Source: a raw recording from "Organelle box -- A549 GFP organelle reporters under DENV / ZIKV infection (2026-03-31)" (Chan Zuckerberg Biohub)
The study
Live human lung adenocarcinoma cells (A549), each well carrying one GFP-tagged organelle marker, were imaged in 3D on a spinning-disk confocal in uninfected, Dengue-infected and Zika-infected wells. For this marker, the listed conditions are uninfected (wells A4, B4) and Dengue (well C4).

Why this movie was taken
It is one uninfected control field, from well A4, in a collection made to follow organelles over time with and without virus; it was not chosen for any event. Left panel: GFP-tagged PEX3, a peroxisome marker, as a maximum projection that may not span the whole cell depth, reduced in size, gamma 0.7; the brightest parts can saturate. Right panel: label-free phase of the same field, one plane, reconstructed from brightfield. No nuclear, membrane or infection channel is shown. Scale 0.352 µm per pixel. Only four frames, at 0, 6, 12 and 18 h after the first frame, so cells can move, divide or detach unseen between frames. Contrast is fixed; bleaching, drift and focus are not corrected. Fields of one well may overlap and are not independent replicates.

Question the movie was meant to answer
Without virus, how do the distribution and brightness of the peroxisome signal, and the number, shape and arrangement of the cells, compare across the four time points?

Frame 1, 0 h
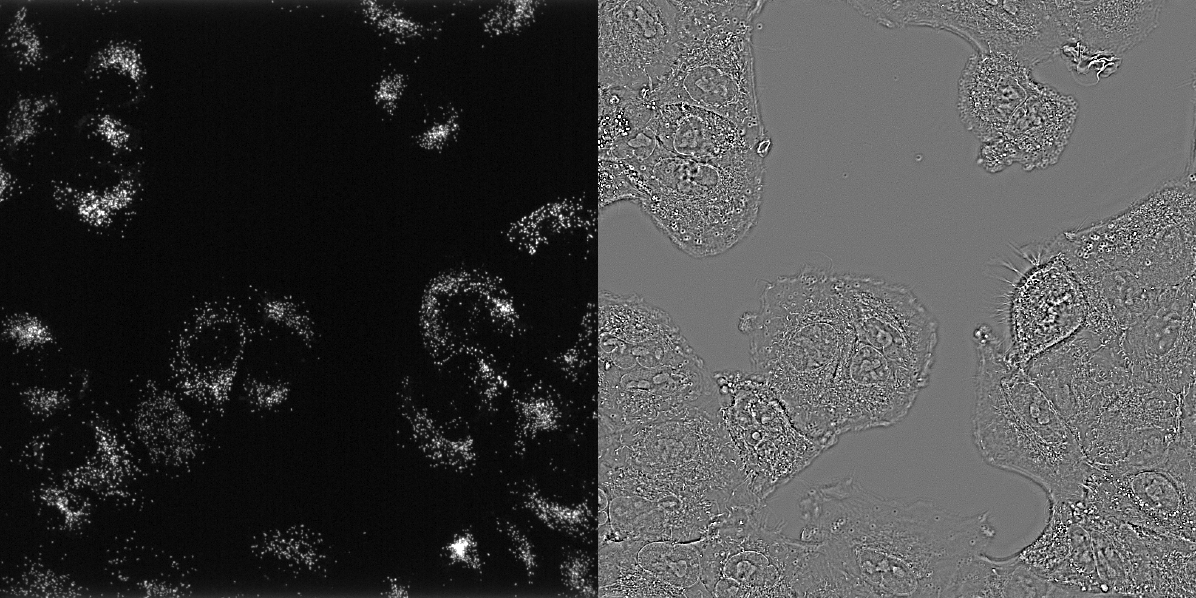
These are A549 cells, a lung adenocarcinoma line with alveolar epithelial features, growing as spread islands that touch at a few edges and leave about a third of the field as bare substrate. Their peroxisomes oxidise very-long-chain fatty acids, handle hydrogen peroxide, help make ether lipids and, in other work, serve as a platform for antiviral MAVS signalling. PEX3 sits in the peroxisomal membrane and docks PEX19, which delivers newly made membrane proteins, so GFP-PEX3 marks the organelle's membrane rather than its enzyme activity. Peroxisomes usually multiply by growth and division and travel along microtubules. Flaviviruses can reduce peroxisome numbers, in A549 cells too [PMC8874546], so this uninfected field shows how far the population varies without virus.

At the start, the peroxisomes are mostly separate puncta, with little diffuse signal between them. Many cells gather them beside the nucleus, probably near the microtubule-organising centre; one cell in the central island rings its nucleus with them and packs more on one side, leaving the nuclear area nearly empty. A compact neighbour instead carries dimmer puncta scattered across its body, so cells already differ in arrangement and perhaps in marker expression. Most cells are flat, with broad lamellae at free edges. One cell bordering the right-hand island has pulled in, leaving fine retraction fibres. It shows no nuclear outline or nucleoli but a coarse central band, probably condensed chromosomes, so it is probably in mitosis. Its peroxisomes lie in an arc along the free side and stay out of the band.

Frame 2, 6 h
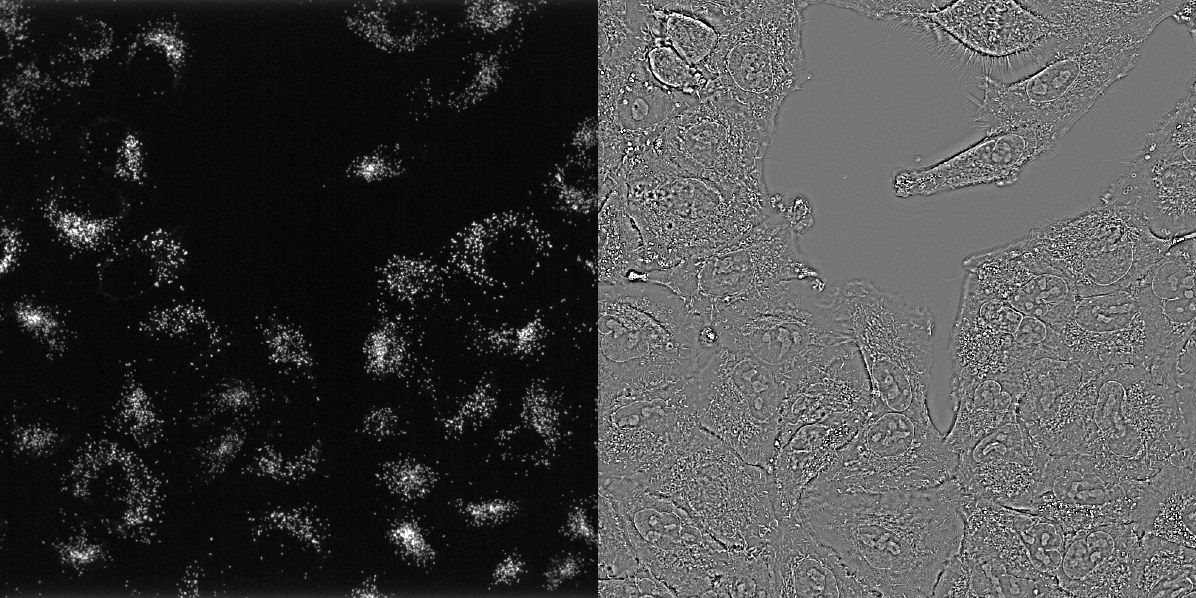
The uninfected cells are closing the gaps between islands, and bare substrate has fallen from about a third of the field to about 15%. The left, central and lower groups have become one nearly continuous sheet, which already meets the right-hand island below a narrow, closing cleft; bare substrate remains mainly above. Spreading and migration probably did most of this, but cells are also dividing. A cell at the upper island has pulled in on fine retraction fibres and carries a column of short, dense threads without a nuclear outline, very likely chromosomes lined up at metaphase. Its peroxisomes avoid this plate and lie mostly on one side and beneath it. Two compact, closely apposed cells at the upper left look like recent daughters, with dim peroxisomes gathered toward one side. The earlier retracted cell is no longer recognisable, and flat cells occupy its place, consistent with division and respreading, though it may have moved.

Below the upper island's metaphase-like cell, an elongated cell reaches into the open space, its peroxisomes gathered between nucleus and narrow tip, which suggests polarised organisation, although the migration direction is uncertain. Elsewhere peroxisomes remain discrete, as juxtanuclear clusters, rings or scattered puncta. More clusters occupy the lower right, fitting more cells there; nothing indicates a general change in PEX3 brightness per cell.

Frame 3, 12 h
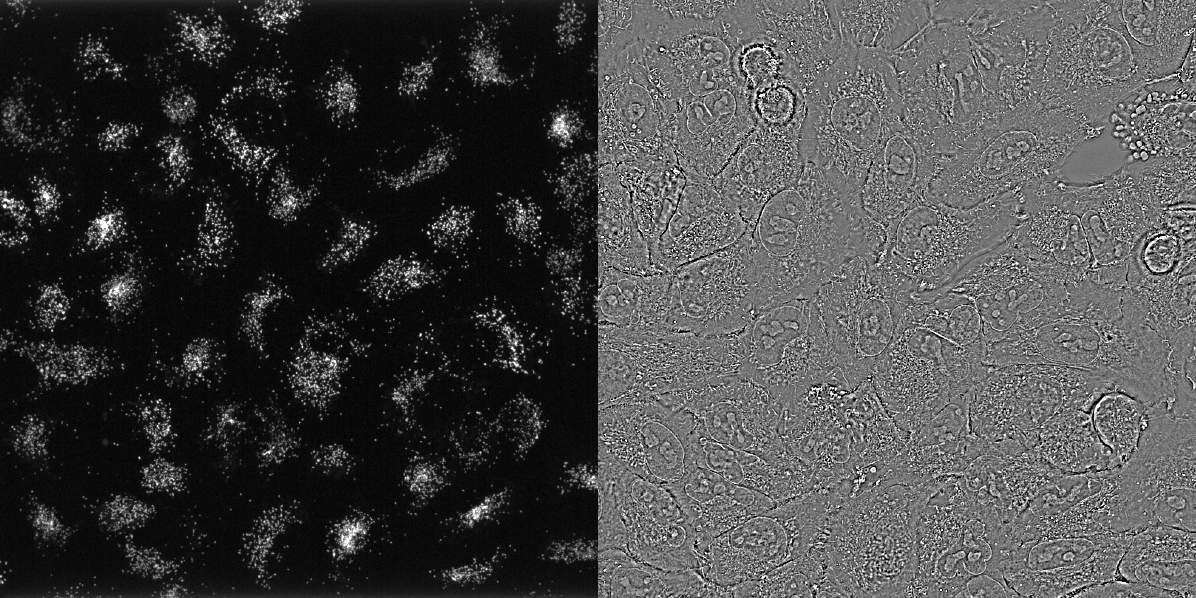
The uninfected cells have closed almost all the open substrate and now form a nearly confluent sheet, with one small gap left at the upper right, well under 1% of the field. Peroxisome clusters are clearly more numerous, so more cells now occupy the field. Migration into view, spreading and division could all contribute, and the six-hour interval hides their shares. The elongated cell can no longer be identified.

A flat cell near the lower edge seems to be entering mitosis: where a nucleus with large nucleoli lay at 6 h, there is now a nuclear-sized mass of coarse threads without clear nucleoli, which fits prophase chromatin. Its peroxisomes still form a crescent beside the mass.

Several other cells are rounded. One of an adjacent round pair at the upper left, another at the right edge, and a larger one at the lower right carry peroxisomes spread through the body instead of in a juxtanuclear crescent; the other member of the pair shows only a few puncta. Mitosis could explain this, but the round pair are only about 12 µm across, so they could be small daughters or shrinking cells. The cell beside the gap has a blebbed edge, perhaps from cortical contraction, migration or early death.

Most flat cells keep discrete juxtanuclear clusters or crescents. Brightness still differs between cells without a clear overall shift, so the added signal mainly reflects more cells, not more PEX3 in each.

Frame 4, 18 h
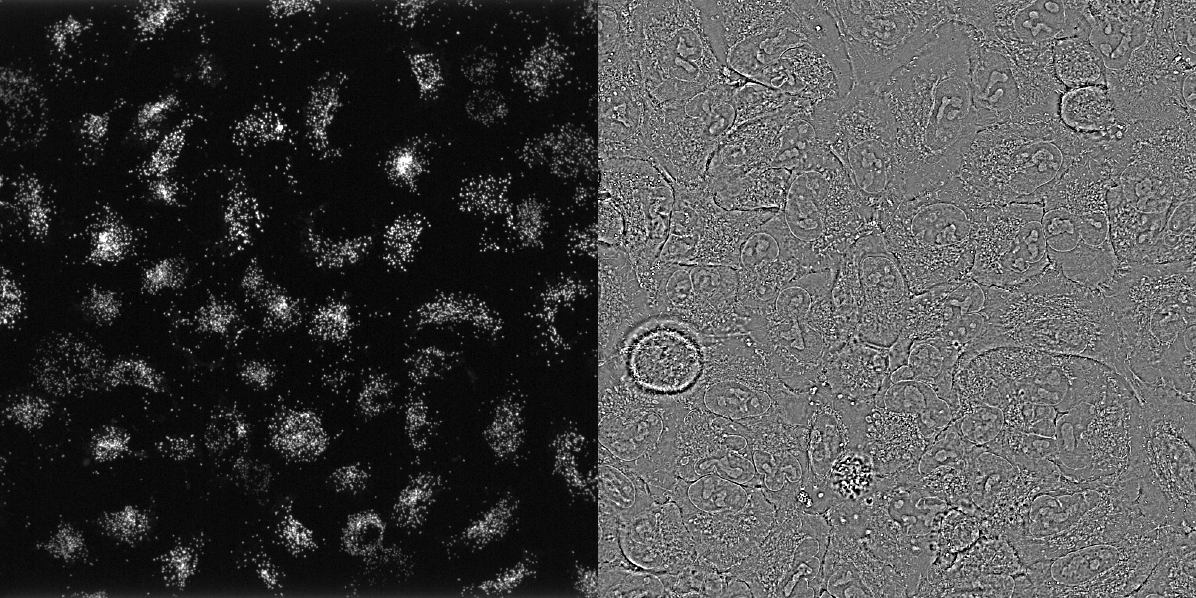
The uninfected cells have completed the monolayer: the last gap is closed, and some cell bodies look narrower, with closely spaced nuclei, as more cells share the same area. Turnover continues within the sheet. The round cells of 12 h are gone and flat cells occupy their places, consistent with division and respreading, though detachment remains possible. A large round cell at the left, more than 20 µm across, now carries dim peroxisomes dispersed through its body with no nuclear void, probably in mitosis. Two compact, adjoining cells at the upper right have similarly faint, scattered peroxisomes and may be recent daughters; rounding also lifts cells, so part of the dimness could be optical. A small rounded cell near the lower edge differs: its bright peroxisomes form a ring around a still-empty nuclear area, so rounding alone does not disperse them.

A shrunken, granular body in the lower centre, with only weak PEX3 signal and fragments nearby, suggests one cell has died, so some death probably occurs without virus.

Flat cells still hold discrete peroxisomes in juxtanuclear clusters or in crescents and sparse rings around nuclei. Filling of the field has changed cell arrangement more than peroxisome organisation, with no evident sheet-wide loss or gain of PEX3 brightness.

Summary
A549 cells build an epithelial sheet by spreading, migrating and probably dividing, while peroxisomes handle fatty acids and hydrogen peroxide. GFP-PEX3 marks the membrane of these organelles, not their activity. At 0 h the cells formed flat islands with broad free lamellae, and peroxisomes lay as separate puncta, often gathered beside or around nuclei; one retracted cell was probably in mitosis. By 6 h several islands had joined, an elongated cell reached into the remaining space, and a cell at the upper island showed a metaphase-like plate with peroxisomes kept outside it. By 12 h only one small gap was left, more peroxisome clusters filled the field, some cells had rounded, and one flat cell looked like prophase. By 18 h the sheet was closed. A large round cell, probably mitotic, had dispersed peroxisomes, and one shrunken body suggested a death. Throughout, most flat cells kept discrete juxtanuclear clusters, crescents or rings, probably positioned by microtubules, so sheet formation did not require a visible reorganisation of peroxisomes. No division was followed from start to finish, so proliferation and immigration cannot be separated.

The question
Partly. Without virus, bare substrate falls from about 32% of the field at 0 h to 15% at 6 h, below 1% at 12 h and none at 18 h. Cells become about 1.4 to 1.8 times as numerous, depending on whether peroxisome clusters or nuclei are counted. Covered area itself grows about 1.5-fold, so much of the rise fills open space and narrowing of cell bodies is at most modest. Total PEX3 signal rises about 1.6-fold, roughly in step with cell number, while the contrast of individual puncta changes by only about 10%. Within flat cells the signal stays punctate and mostly juxtanuclear. These counts are approximate: cells were not individually segmented, the projection may miss depth, and bleaching, focus and saturation are uncorrected. Three other uninfected fields, two from a second well, also fill in without a general change in puncta contrast, though more slowly. No virus effect is tested here, but density changes must be considered in any comparison.

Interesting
1. Probable mitotic cells differ in where their peroxisomes lie. The metaphase-like cell at 6 h, and the probable mitotic cell at 0 h, hold them mostly on one side of the chromosome band, whereas the large round cell at 18 h spreads them throughout. Other human cells gather peroxisomes at the spindle poles during division [PMC2633614], so stage, spindle angle or uneven sharing could explain the difference. I am fairly sure of the 6 h plate, less of the others. A chromatin marker and imaging every few minutes in 3D would test it, with puncta counted in each daughter.

2. The elongated cell at 6 h holds its peroxisomes between nucleus and narrow tip. They may follow a polarised microtubule array, or simply fill the available cytoplasm. Confidence is low, from one cell in one frame. Tracking migrating cells with centrosome and microtubule markers, then depolymerising microtubules, would separate these.

3. Flat neighbours differ in PEX3 brightness and compactness in every frame. This could reflect tagged-protein level, peroxisome abundance or cell-cycle stage. I am confident in the variation, not its cause. Co-staining PMP70 and catalase with a cell-cycle reporter would help; excess PEX3 can itself trigger pexophagy [PMC8147788], so tag level should be measured too.

